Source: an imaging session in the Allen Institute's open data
# Drowsiness splits the parvalbumin cells of visual cortex, while running excites most of them

About fifteen minutes into this session, the mouse stopped moving and its pupil shrank to half its usual width. Dots kept streaming across the screen. In its visual cortex, many fast inhibitory neurons became more active, and over a third of those recorded were more active in drowsiness than during running. Other neurons of the same class, some only 50 µm away, grew quiet. When the mouse ran, both groups rose together.

These were parvalbumin (PV) interneurons, which are often treated as a single brake on cortical activity. Their summed response to the dots fitted that picture fairly well. Their response to the animal's state did not. Total PV activity had two highs, one in drowsiness and one early in a run, with the low point in alert rest between them.

## The cells and the experiment

Most PV cells are fast-spiking basket cells. They collect excitation from many nearby pyramidal neurons and return inhibition to those neurons' cell bodies, which limits how strongly and when they fire. A minority, the chandelier cells, contact the start of the axon instead.

The Allen Institute's OpenScope programme imaged PV cells carrying the calcium indicator GCaMP6s in one male mouse, 160 days old, for 63 minutes. The mouse was head-fixed on a wheel and watched passively. Four areas were recorded together, each at about 170 and 265 µm deep, in layer 2/3. They yielded 63 distinct cell bodies: 14 in primary visual cortex (V1), 21 in the anterolateral area (AL), 9 in the anteromedial area (AM) and 19 in the posteromedial area (PM).

For 50 minutes the mouse saw 1,989 one-second displays of moving dots. The dots filled the screen, occupied only a round patch, or formed a patch moving against a background. They varied in speed, density and coherence, the fraction of dots moving the same way. Twelve minutes of flashed spots followed.

The cells' calcium signals wandered continuously instead of forming rare, isolated events, as expected of neurons that fire fast and steadily. Activity is therefore given in units of each cell's standard deviation (SD) over the session. "Rest" means at least eight seconds since the wheel last turned. Rest counts as "drowsy" when the pupil was under 60% of its median diameter and "alert" when it was over 85%. No EEG was recorded, so drowsiness is an inference, and it may have included light sleep.

The pupil also followed the light. It widened by about a third when a lone patch left the screen darker, and it was about 30% narrower under the flashed spots than under the dots, even during running.

## At rest, PV cells pull in opposite directions

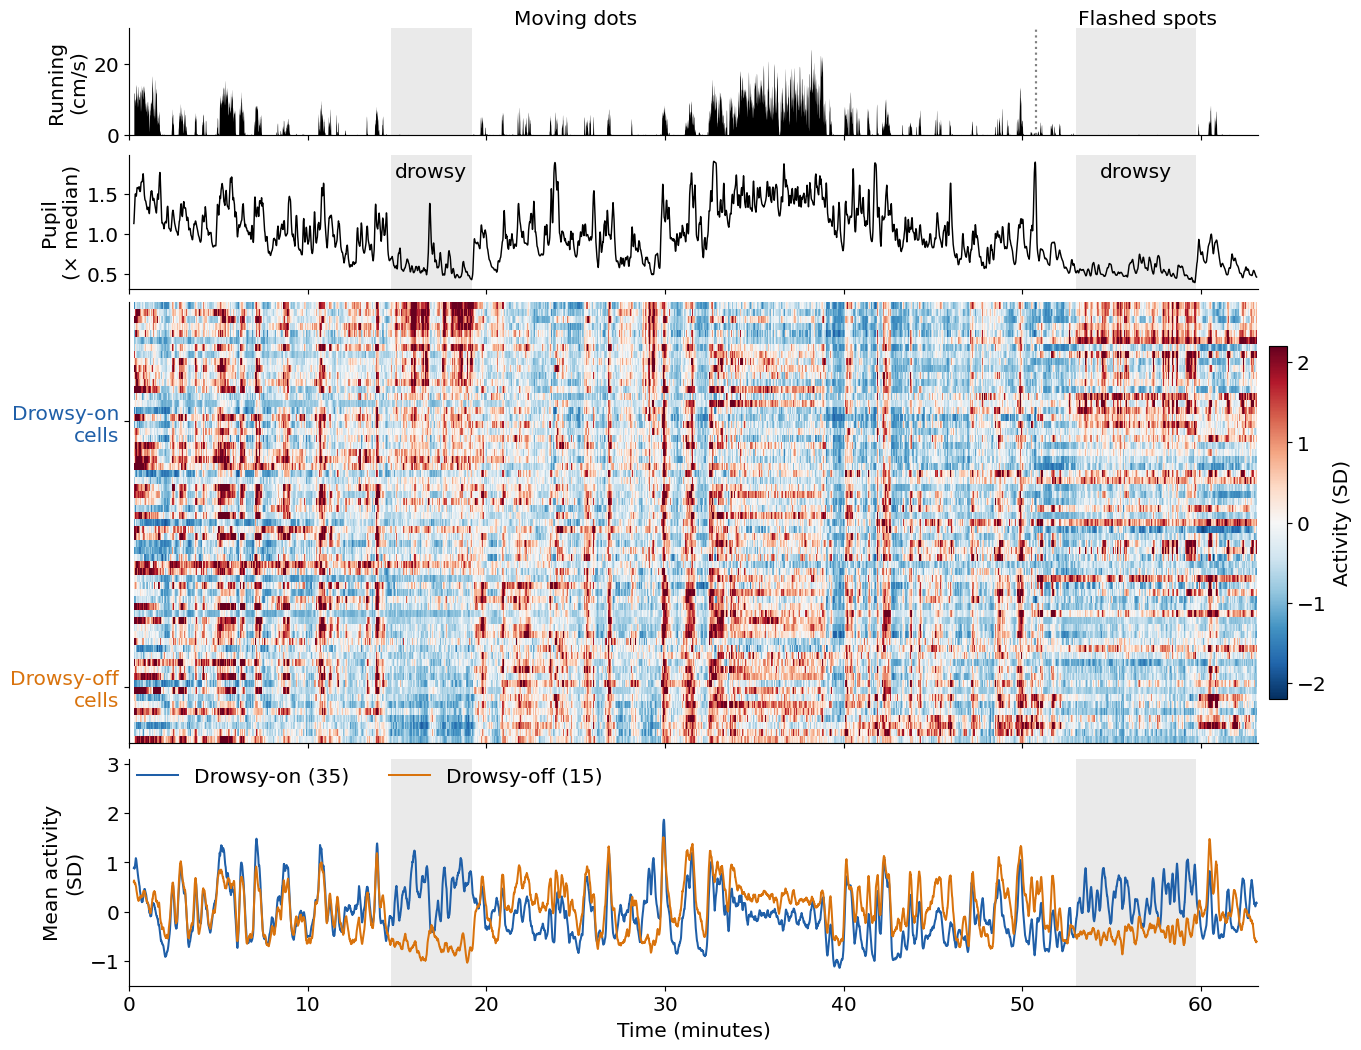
The figure shows the whole session, with one row per cell, ordered by its relation to the pupil at rest. Running bouts make vertical stripes through nearly every row. The two long drowsy spells instead pull the top and bottom rows apart.

Of the 63 cells, 35 became reliably more active as the resting pupil narrowed, after allowing for what was on the screen. I call them drowsy-on cells. Another 15, the drowsy-off cells, became less active. From alert to drowsy rest, the drowsy-on cells rose by 1.0 SD and the typical one grew 1.6 times brighter. The drowsy-off cells fell by 0.5 SD, to 0.7 of their brightness. These names mark the ends of a continuum, with no gap between them.

The split could close within seconds. Near minute 17 the mouse twitched without running, and its pupil widened by half, or briefly much more during three dark displays. Drowsy-on cells dropped by 1.0 SD and drowsy-off cells rose by 0.6 SD, and they stayed there when dots filled the screen again. Two other arousals with little movement pushed the groups in the same directions.

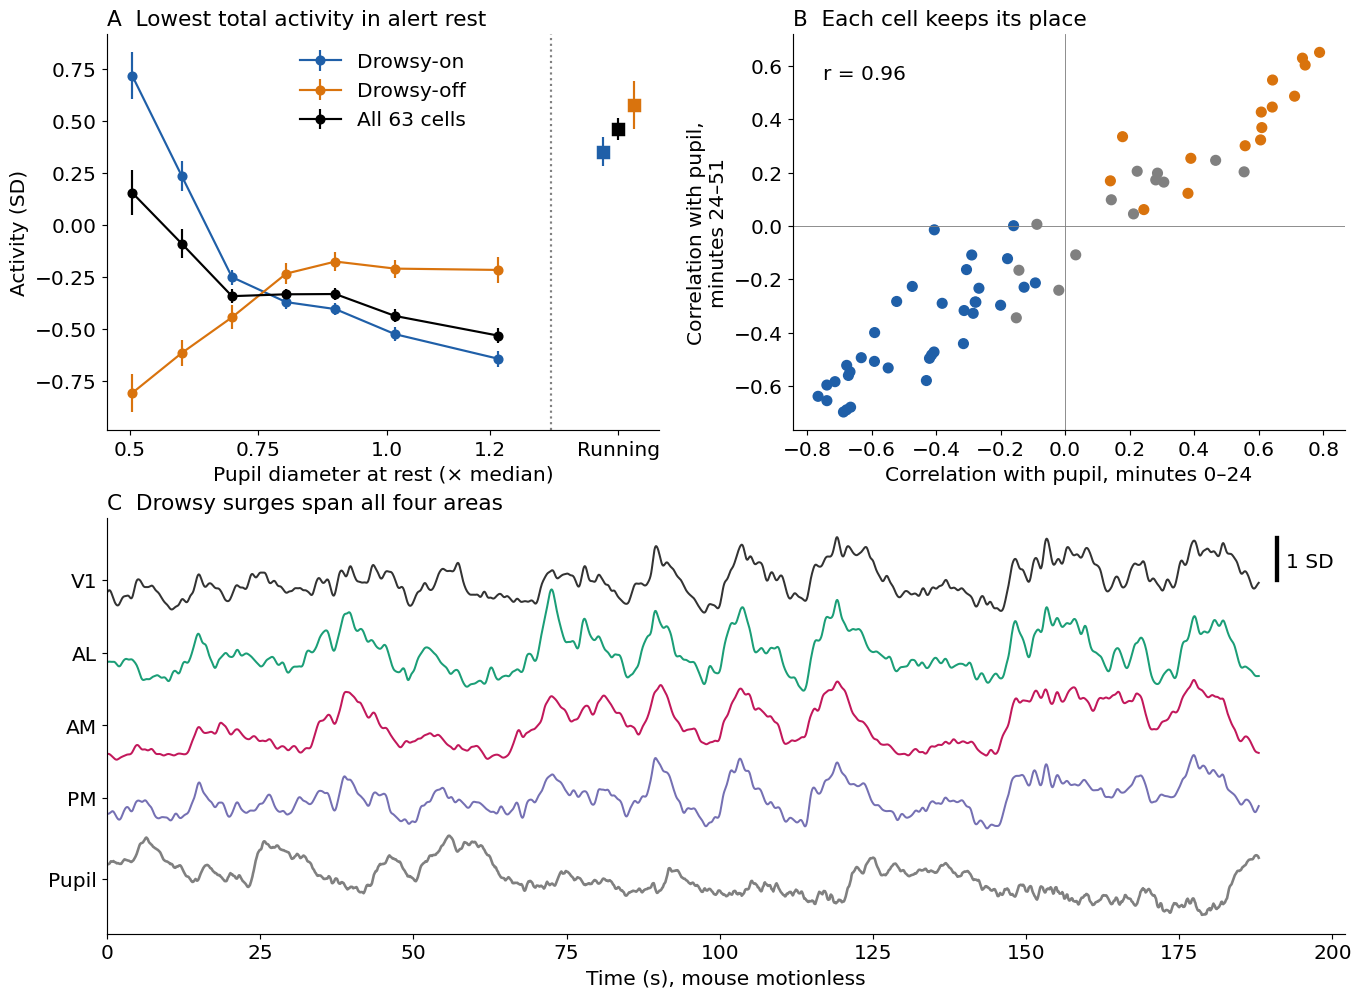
The groups diverged most at the narrowest pupils (panel A), and each cell kept its place on the continuum (panel B). Its coupling to the pupil in the first 24 minutes predicted its coupling in the next 27 almost perfectly (r = 0.96 across cells). The order largely survived the change to flashed spots (r = 0.75). Under that stimulus 32 of the 35 drowsy-on cells kept their sign, but only 8 of the 15 drowsy-off cells did, so the drowsy-off behaviour is the less constant half of the split.

As the resting mouse drifted between states, this allegiance mattered more than distance. Two drowsy-on cells in different areas had a mean correlation of 0.44. A drowsy-on and a drowsy-off cell in the same small field had a mean correlation of 0.00. Within alert rest alone or drowsy rest alone, however, such neighbours correlated at 0.22 and 0.24, nearly as much as distant drowsy-on cells. Changes of state moved the groups apart, while their other fluctuations stayed partly shared.

Six of the eight fields contained both kinds. Drowsy-off cells were commonest in PM (8 of 19) and in the deeper fields (12 of 35, against 3 of 28 in the shallower ones), though these counts are small.

The split survived allowing for gaze direction, and it held whether or not the glow of surrounding fibres was subtracted. It also held more than 30 seconds after any running. Allowing for recent running did weaken the drowsy-on cells' mean correlation with the pupil, from −0.48 to −0.28, so recovery from exercise may contribute.

Shifts of focus may contribute too. Some cells halved and others doubled in resting brightness over the session, and those that dimmed tended to be drowsy-on (r = 0.34). Focus is unlikely to be the main cause, because both kinds occurred among the 20 cells whose brightness held steady, and the surrounding fibres brightened with drowsiness in all eight fields.

Other work suggests a mechanism. Bugeon and colleagues (Nature, 2022) found that putative basket cells in V1 were most active in synchronized, low-arousal states, whereas putative chandelier cells did the opposite. State preference across interneuron types tracked their acetylcholine receptors. My guess is that falling acetylcholine releases some PV cells and withdraws support from others. It would be too much to call the drowsy-off cells chandelier cells. Those concentrate at the top of layer 2, and the drowsy-off cells here tended to lie deeper.

## Drowsy activity comes in slow surges

The drowsy rise was uneven (panel C above). The longer spell lasted nearly seven minutes, under the flashed spots, whose light accounts for part of its narrow pupil. In it the population produced 18 surges. A typical surge was 1.0 SD high and 6 seconds wide, and lifted 58% of the cells by more than half an SD. Surges came a median of 22 seconds apart, without a regular beat. The earlier spell, under moving dots, contained 10 somewhat smaller surges about 28 seconds apart.

All four areas surged together, with correlations of 0.63 to 0.83 between them. The wheel was motionless for 16 of the 18 surges. They arose when arousal was lowest: the pupil was 8% narrower than its already small average in the four seconds before a peak, and it widened after 15 of the 18.

Drowsy-off cells also rose during surges, by about a third as much as drowsy-on cells. This argues against the simplest account of the split, in which one group directly silences the other. The cells seem to share a surge input while a slower influence sets their levels apart.

Head-fixed mice often fall asleep during imaging (Turner and colleagues, eLife, 2020), and PV calcium activity climbs during episodes of slow-wave sleep (Niethard and colleagues, Journal of Neuroscience, 2021). The surges may be bouts of sleep-like rhythmic input from the thalamus, each ended by a small arousal. That is a guess which would need electrical recording to test.

## Running recruits both groups, then loses its grip

The mouse moved for 27% of the session. Running raised activity reliably in 52 of the 63 cells and lowered it reliably in none. The population stood 0.87 SD above alert rest during running, compared with 0.48 SD in drowsiness. After a start, both groups reached half their rise in about 1.5 seconds or less and peaked at about 7 seconds. Running lifted the groups without binding them more tightly: neighbours of opposite allegiance correlated at 0.25, much as they did within either resting state.

A cell's response to running said nothing about its response to drowsiness (r = −0.03 across cells). One arousal dial cannot easily explain this. It suggests two separate influences: a broad excitation linked to movement, and a state signal whose sign depends on the cell.

In Bugeon's study, putative basket cells were less active in running than in synchronized rest, whereas running excited PV cells in the experiments of Pakan and colleagues (eLife, 2016). Over a third of the cells here did both, depending on which kind of rest was the reference. Some disagreement between studies could arise from how much drowsiness their resting baselines contain.

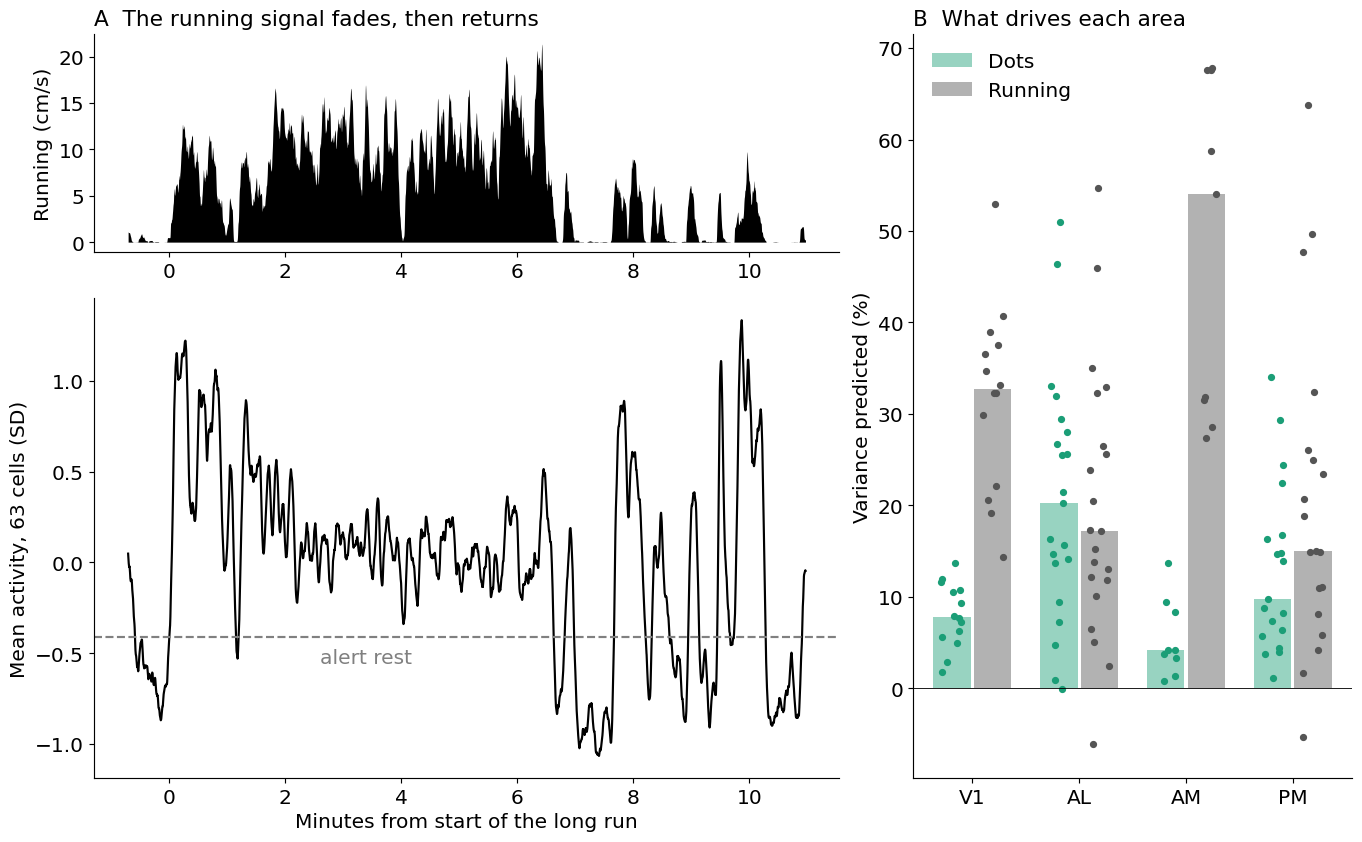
The running signal faded with time (panel A). Between 6 and 20 seconds into a bout, the population stood 1.33 SD above alert rest. Beyond 90 seconds it stood only 0.48 SD above, and all 63 cells had declined. Yet the mouse was by then running faster, 12 against 7 cm/s, with a wider pupil.

That late figure comes from a single run of about six minutes. Activity declined in all four bouts that lasted over 50 seconds, though in two of them the mouse was also slowing. When the long run ended, the cells sank about 0.5 SD below their usual alert resting level, having been 0.3 SD below it just before the run. A minute later a slow, short bout raised them by almost 1.5 SD, which rules out bleaching of the indicator.

These PV cells therefore signalled a recent start of running more strongly than sustained running. Noradrenaline axons in cortex are active in brief bursts, whereas acetylcholine axons stay active through locomotion (Reimer and colleagues, Nature Communications, 2016). A transient and a sustained input of this kind, perhaps acting through the pyramidal neurons, could produce the peak and the plateau. Slow adaptation within the cells could also explain the fade and the small undershoot. Dimming by increased blood volume could contribute and was not measured.

## Movement dominates AM, while AL is the most visual

Full-screen dots excited 55 of the 63 cells more than a small patch alone did. This difference is the measure of visual response used here, since there were no blank trials, and it includes any response to the extra light. It appeared about 0.1 seconds after the dots and peaked as they ended. It averaged 0.33 SD in AL, 0.29 in V1, 0.16 in PM and 0.09 in AM.

The areas differed sharply in what governed their PV cells (panel B above). In stretches of data held out for testing, running predicted 54% of the variance of the median AM cell, and the dots only 4%. The corresponding figures were 33% and 8% in V1, 15% and 10% in PM, and 17% and 20% in AL. AM also kept the most of its running signal through the long run: 56%, against 23% in AL.

AM lies near parietal and retrosplenial cortex, and movement-related input from such regions is a plausible source. But only nine AM cells were sampled, and these dots may simply have suited them poorly.

State altered the visual response too. In the block of trials that held most of the drowsiness, the response fell from 0.29 SD in alert rest to 0.12 SD in drowsy rest. The drop was less certain when all blocks were pooled. It was clearest in PM, where the small patch became as effective as the whole screen. The eye stayed open and still followed the dots, but the drowsy pupil had only about a third of its alert area, so some of the loss may be optical.

Repetition did little. A full-screen display was no less effective after another one than after a patch (0.25 against 0.21 SD). The response to the standard dots varied across the four blocks (0.26, 0.15, 0.21 and 0.18 SD) without a steady decline.

## The summed response ignores coherence

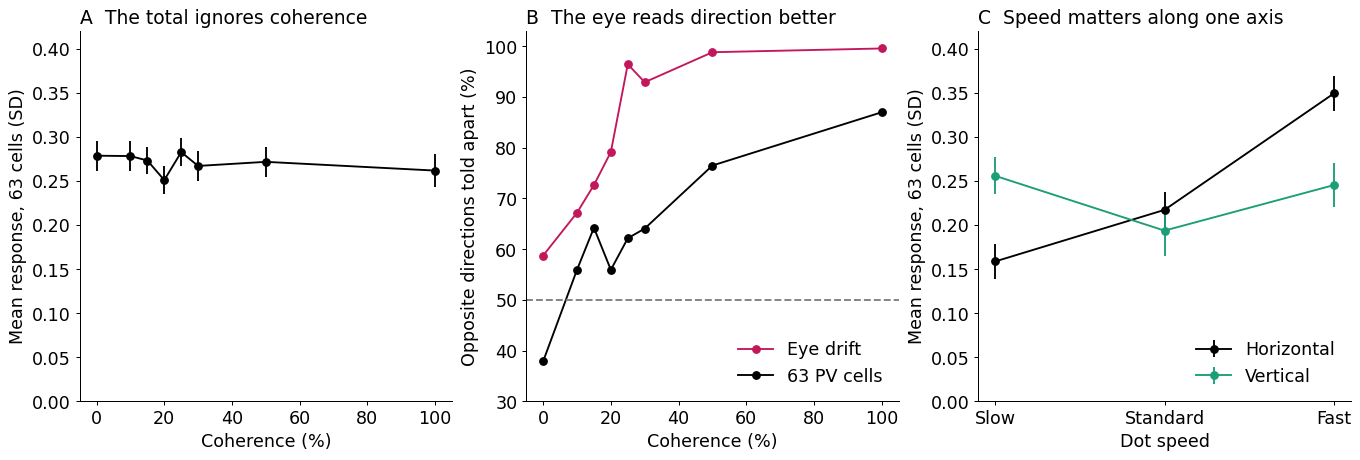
Dots moving at random drove the population as strongly as dots moving in unison: 0.28 against 0.26 SD, with no trend across eight coherence levels (panel A). A ninefold increase in dot density did not raise the response either.

The flat total hid a wide redistribution. Coherence weakened the responses of 22 cells, nearly all in V1 and AL, and strengthened those of 17. The V1 response fell from 0.37 to 0.26 SD, while the AM response rose, less certainly, from 0.09 to 0.16 SD. The AM trend agrees with the stronger coherent-motion responses that Sit and Goard (Nature Communications, 2020) found in the mouse's dorsal-stream areas.

Direction biases were common but modest. Forty-four cells distinguished among the three directions shown, and 24 distinguished the two opposite horizontal directions. The typical responsive cell answered one of that pair about 1.4 times as strongly as the other. The pattern across all cells ranked a pair of opposite-direction trials correctly 87% of the time at full coherence and 76% at half coherence. Across coherences of 10 to 30% it managed only 61%, slightly but reliably above chance.

The mouse's eye did much better (panel B). It drifted reflexively with the dots, and that drift separated the two directions 96% of the time at only 25% coherence. The visual system thus held motion information that this small PV sample barely showed. Eye movements do not appear to explain the cells' biases: at low coherence, the neural direction signal was unrelated to the eye's drift from trial to trial.

Broad pooling is the probable reason for the flat total. Random dots excite many direction-tuned neurons a little, and coherent dots excite fewer of them strongly. A PV population summing across them all would see little change. Single cells seem to pool less evenly, which fits the finding that PV cells are wired more strongly to pyramidal cells with similar responses (Znamenskiy and colleagues, Neuron, 2024).

## Fast horizontal motion and large patches raise the total

Speed did change the summed response, but only along one axis (panel C). For horizontal motion, a roughly ninefold increase in speed more than doubled it, from 0.16 to 0.35 SD. The change was positive in 54 of the 63 cells and in every area. For vertical motion, the slowest and fastest dots gave 0.26 and 0.25 SD. This difference between axes was well beyond chance (p < 0.001).

The mouse ran through most of these trials, though the smaller set of stationary trials showed the same pattern. One guess is that the neurons feeding these PV cells favour the fast horizontal flow that turning and running produce. Because the eye followed the dots, speeds on the retina differed somewhat from those on the screen.

A small patch moving against its background added almost nothing to the response to uniform motion (0.02 SD). The largest patch, over twice the standard width, added 0.17 SD. The small patches may simply have missed most cells' receptive fields, which could not be mapped here. The session therefore cannot say whether these cells help to separate a moving object from its background.

## What this session adds

This is one mouse, with two long drowsy spells, a few cells in each field and no record of the pyramidal neurons they inhibit. Calcium is an indirect measure of firing. The area differences and the long run especially need repeating.

The firmest result is that PV cells a few cell bodies apart had stable and opposite relations to arousal at rest, which a comparison of running with sitting would have missed. If their calcium reflects their output, then a drowsy cortex and a running cortex both receive more PV inhibition than an alert resting one, but from differently weighted sets of cells.

